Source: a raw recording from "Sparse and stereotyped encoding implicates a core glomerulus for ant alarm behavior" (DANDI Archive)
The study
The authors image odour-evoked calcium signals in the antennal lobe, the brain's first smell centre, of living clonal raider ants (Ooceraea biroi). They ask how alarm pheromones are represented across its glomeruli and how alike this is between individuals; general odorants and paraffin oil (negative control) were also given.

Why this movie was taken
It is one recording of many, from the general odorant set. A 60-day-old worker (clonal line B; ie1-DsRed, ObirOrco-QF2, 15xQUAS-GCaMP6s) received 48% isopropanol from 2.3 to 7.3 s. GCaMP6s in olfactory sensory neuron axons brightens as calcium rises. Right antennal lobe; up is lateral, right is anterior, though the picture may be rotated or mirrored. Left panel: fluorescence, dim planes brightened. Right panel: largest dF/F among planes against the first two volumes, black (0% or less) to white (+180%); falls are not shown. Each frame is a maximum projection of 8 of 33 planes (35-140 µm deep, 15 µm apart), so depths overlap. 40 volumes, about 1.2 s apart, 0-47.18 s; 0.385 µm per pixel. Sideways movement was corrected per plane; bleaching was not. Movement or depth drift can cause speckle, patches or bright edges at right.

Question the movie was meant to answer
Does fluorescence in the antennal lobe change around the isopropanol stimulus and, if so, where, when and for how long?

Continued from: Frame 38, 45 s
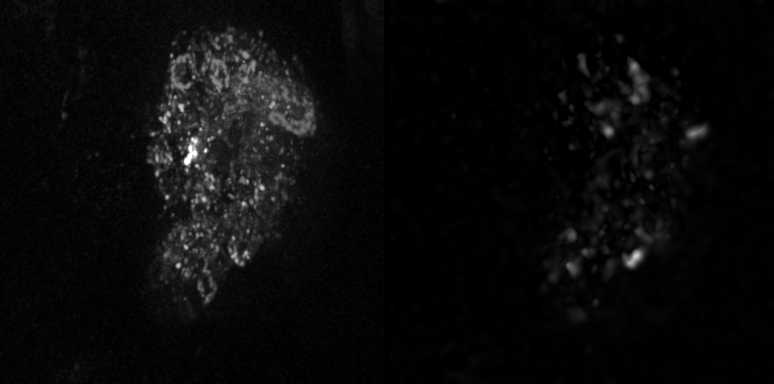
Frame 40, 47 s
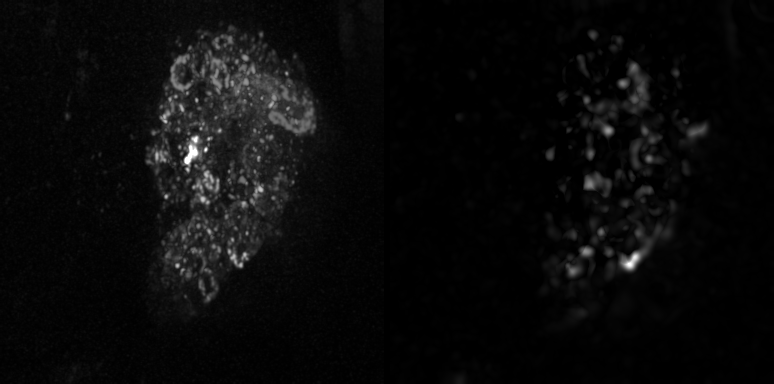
The antennal lobe rocks once more as the recording ends, about 40 s after isopropanol ended, and the olfactory sensory axons are no longer responding to the odour. At 46 s the lobe lies close to its early position and most dF/F collapses: the edge-glomerulus bar and the V where the lobe narrows vanish as the crescent of terminals beneath the V breaks up in the resting GCaMP6s. At 47 s both return with that crescent, and a new patch lies over a terminal cluster that has become brighter and clearer below the brightest terminals. The bar therefore probably reflects an offset position, which the lobe briefly left.

This last view nearly repeats that of 12 and 15 s, which makes it a natural control. The V and the patch over the reappearing cluster come back with the anatomy, so they were movement. The patch beside the edge glomerulus, about 31% at 12 s, is now about 5%, and the hook and neighbouring rises in the middle of the lobe are also nearly gone. Depth alone therefore does not explain those, and bleaching of a few per cent is too small.

Overall, large movements produce the strongest changes, but a weak rise during and after isopropanol is probably a real, temporary response of several glomeruli.

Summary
Olfactory sensory neurons carry odour information from the antenna to glomeruli in the antennal lobe. Odour opens receptor-Orco channels, the neurons spike, and calcium enters their axon terminals, where GCaMP6s reports it as input to the lobe. At 0 s the terminals showed resting fluorescence, some forming ring-like glomeruli. The lobe shifted in depth between 0 and 1 s, so the baseline blends two positions.

During isopropanol (2.3-7.3 s), mean lobe fluorescence rose by about 5% at 5 s and 12% at 6 s, with patchy dF/F rises, while the anatomy stayed close to that at 1 s. An edge patch peaked near 53% at odour offset, was about 30% from 12 to 18 s and near 4% by 28 s. From about 12 to 21 s, changing glomerular outlines showed rocking through depth. Large excursions at 22, 24, 25 and 29 s brought strong, widespread dF/F that collapsed as the earlier anatomy returned; the 24 s position differed from the other three. A smaller excursion followed at 31 s. The lobe was then steadier, shifted at 40 s, held a slightly offset position and rocked at 46-47 s.

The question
Yes, probably. A weak rise follows isopropanol, starting by about 5 s and peaking around 6-7 s. It is strongest in patches along the side opposite the brightest terminals and in the middle of the lobe, declines over roughly 10 s after offset and is essentially gone by about 27 s. Later volumes with similar anatomy lack most of these patches: at 47 s the view repeats that of 12 s, but the edge patch is about 5% instead of 31%. The bright arc where the lobe narrows and the bar on the edge glomerulus follow depth instead, and the strongest rises (22, 24-25 and 29 s) are probably movement.

The limits are real. This is one trial, and hidden planes may have moved. A second isopropanol recording from this ant was too unsteady to test repetition. Two other ants given isopropanol showed a smaller lobe-wide rise, about 5%, peaking at 7-8 s; this ant's propionic acid recording showed none. No paraffin-oil recording was examined. A weak response suits the age: 48% isopropanol evokes far weaker lobe-wide responses in 60-day-old workers than in young ones (PMC11265976). Falls are not shown, and bleaching was not corrected.

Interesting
1. The lobe made abrupt, irregular excursions, probably in more than one direction, that largely reversed within one or two volumes. Muscle contraction or haemolymph pumping could drive them. I am fairly sure of the movement, not its cause. Filming the antennae, mouthparts and abdomen during imaging, with a calcium-insensitive reference signal, would test this.

2. Several glomeruli have bright rims and darker centres (clear at 47 s). Sensory terminals may concentrate in the outer layer, as axons from honeybee basiconic sensilla do (PMC4148592), leaving the core for other neurites. I am moderately sure, because optical sections and overlapping depths affect the outlines. High-resolution staining of sensory axons, projection neurons and synapses would test it.

3. One terminal cluster stays brightest for nearly the whole recording, including at rest. It could have dense axons, high sensor expression or high resting calcium. The brightness is certain; its cause is not. Anti-GFP staining would measure sensor abundance, and lifetime imaging with a suitable calcium sensor could compare resting calcium.

